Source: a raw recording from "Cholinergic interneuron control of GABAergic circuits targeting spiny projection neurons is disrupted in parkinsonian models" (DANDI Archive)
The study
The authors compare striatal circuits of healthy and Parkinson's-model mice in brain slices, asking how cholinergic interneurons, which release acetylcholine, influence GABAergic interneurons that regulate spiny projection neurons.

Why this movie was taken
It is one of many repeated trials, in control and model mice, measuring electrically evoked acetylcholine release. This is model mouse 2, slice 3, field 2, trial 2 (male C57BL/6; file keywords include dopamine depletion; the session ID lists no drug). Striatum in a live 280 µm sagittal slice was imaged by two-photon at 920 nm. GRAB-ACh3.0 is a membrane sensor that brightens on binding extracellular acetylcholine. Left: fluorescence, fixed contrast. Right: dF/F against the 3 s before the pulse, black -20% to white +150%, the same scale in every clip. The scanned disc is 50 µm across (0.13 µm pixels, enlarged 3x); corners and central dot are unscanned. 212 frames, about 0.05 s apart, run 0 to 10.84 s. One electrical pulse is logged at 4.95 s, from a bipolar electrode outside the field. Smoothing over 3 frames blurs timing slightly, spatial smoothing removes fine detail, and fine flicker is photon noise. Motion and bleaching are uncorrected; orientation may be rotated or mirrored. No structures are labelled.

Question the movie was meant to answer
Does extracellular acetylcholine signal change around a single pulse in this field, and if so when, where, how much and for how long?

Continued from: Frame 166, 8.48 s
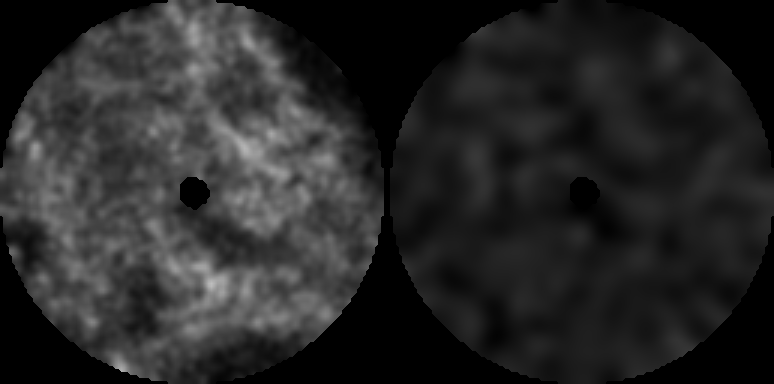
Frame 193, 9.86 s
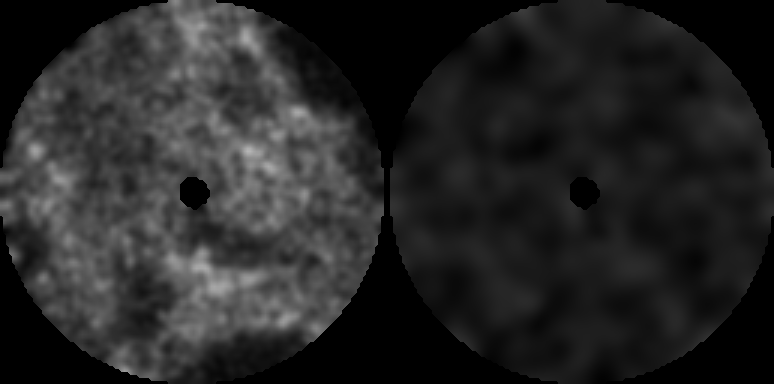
The acetylcholine signal stays at rest from about 3.5 to 4.9 s after the pulse, with no shared release at the sampled moments. GRAB-ACh3.0 remains near or a few percent below 0% dF/F. The dim spots beside and left of the centre change place from one moment to the next, like the resting flicker, and the right-rim patch no longer stands out.

A shared pulse could in principle reset the interneurons' pacemaking, so that they fire together for a few cycles. Nothing here shows such repeated waves. In slices these cells fire regularly or irregularly at about 2-10 Hz, with bursts and silences more common after dopamine loss (PMC9485566), so any alignment would probably have dispersed by now, and weak alignment would go unseen.

The field average has sunk to about 3-4% below zero. The tissue has moved sideways by only about 0.1 µm since the start, too little to lower the whole field, and the fall continues the smooth decline that began before the pulse. Bleaching is the simplest reading, with a slow focus change possible, so it is not good evidence of lower acetylcholine tone.

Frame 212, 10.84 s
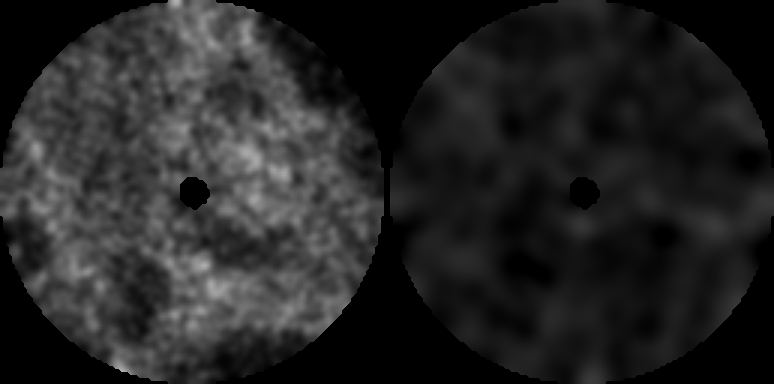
The cholinergic axons end the recording with no further shared release, and the acetylcholine signal stays in its resting range from about 4.9 to 5.9 s after the pulse. GRAB-ACh3.0 remains near or a few percent below 0% dF/F, and its small bright and dim spots keep changing place. The patchier last frame is probably noise, since smoothing has fewer neighbouring frames to average there.

Over the whole trial, one pulse evoked one brief response across nearly the entire patch. It crested within about 0.1 s at 55% dF/F on average, with half the field between about 43% and 69%. It halved by about 0.3 s after the pulse, was down to a tenth by about 0.8-0.9 s, and lost its last few percent by about 1.7-2 s. Cholinergic boutons in this Parkinson's-model slice can therefore still release acetylcholine together, and the tissue clears it. Whether dopamine depletion changed the size or duration of release needs control slices and repeated trials; effects on GABAergic interneurons need separate recordings.

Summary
Cholinergic interneuron axons branch densely through the striatal neuropil. Their acetylcholine acts on nicotinic and muscarinic receptors until acetylcholinesterase destroys it. For almost 5 s before the pulse, this patch showed no shared release, although unsynchronised firing could have gone unseen. The pulse at 4.95 s probably excited many of these axons together. GRAB-ACh3.0 brightened centrally at 4.88-4.93 s, an early start that smoothing and a rim-to-centre scan can explain and that recurs in other fields and mice, and across nearly the whole field by 4.98 s. The field crested at 5.03 s at 55% dF/F on average, with half of it between about 43% and 69%. It then fell roughly exponentially with a time constant of about 0.37 s: to half by 5.24 s, a tenth by about 5.75-5.85 s, and nothing measurable by about 6.7-7 s.

One brief release, followed by hydrolysis, diffusion and unbinding from the sensor, is enough to explain this course. No second shared release or clear undershoot followed through 10.84 s. The slight late negative offset continues a slow decline present from the first frame, so bleaching, or perhaps a focus change, explains it better than lower acetylcholine tone after the pulse.

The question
Yes: extracellular acetylcholine signal rises around the pulse, and this movie answers that clearly for this field and trial. Rest at 0.00-4.78 s, the rise at 4.88-5.03 s, and the decline from 5.09 s show it. A previous trial in the same field gave nearly the same size, time course and pattern. The response covers nearly all the neuropil and reaches about 100% at the right edge. It is weakest, about 10-20%, around the upper-right profile and near the bottom. Resting fluorescence around that profile is not low, so sensor shielded inside a cell is a likelier reason than absent sensor. The response halves within about 0.3 s of the pulse, is down to a few percent by 1.0-1.3 s, and ends by about 1.7-2 s.

Exact onset and spread are only partly answered, because scanning and smoothing blur them. Transmitter concentration, its true lifetime and any effect of dopamine depletion are not answered.

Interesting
1. Neuropil toward the right edge responded more strongly and faded more slowly than the rest (time constant about 0.53 s versus 0.37 s for the field). The previous trial shows the same, more mildly (0.39 s versus 0.33 s), and the right side is not slower in four other fields, so it is probably local to this tissue. Denser boutons alone would raise the response without stretching it; slower clearance or rebinding could do both. Sideways movement was only about 0.1 µm, but focus and margin noise remain. Confidence is moderate that the difference is real and low about its cause. Recentring the field there, and later staining for cholinergic boutons and acetylcholinesterase, would test it.

2. Neither a broad undershoot nor a late rebound appeared. In other work the interneurons' pause is promoted by D2 receptors and lost in animals with Parkinson's-like lesions (PMC12187130), which would fit, but sensor decay or low resting occupancy could hide one. Confidence is moderate that no large, long dip occurred after the signal had decayed, and low about the cause. Interneuron recordings during the pulse, in control and depleted slices with and without a D2 blocker, would test it.

3. The response declined within about 0.15 s of the pulse, without further shared release. Release may be limited by vesicle depletion or muscarinic autoreceptors, though M4 autoreceptor function is reported to be reduced after dopamine loss (PMC11578179), or one pulse may simply trigger a single round. Confidence is high for the early decline and low for the mechanism. Paired pulses with and without a blocker of presynaptic M2/M4 receptors would test it, provided that GRAB-ACh3.0, itself built on the M3 muscarinic receptor (PMC10272411), still responds.

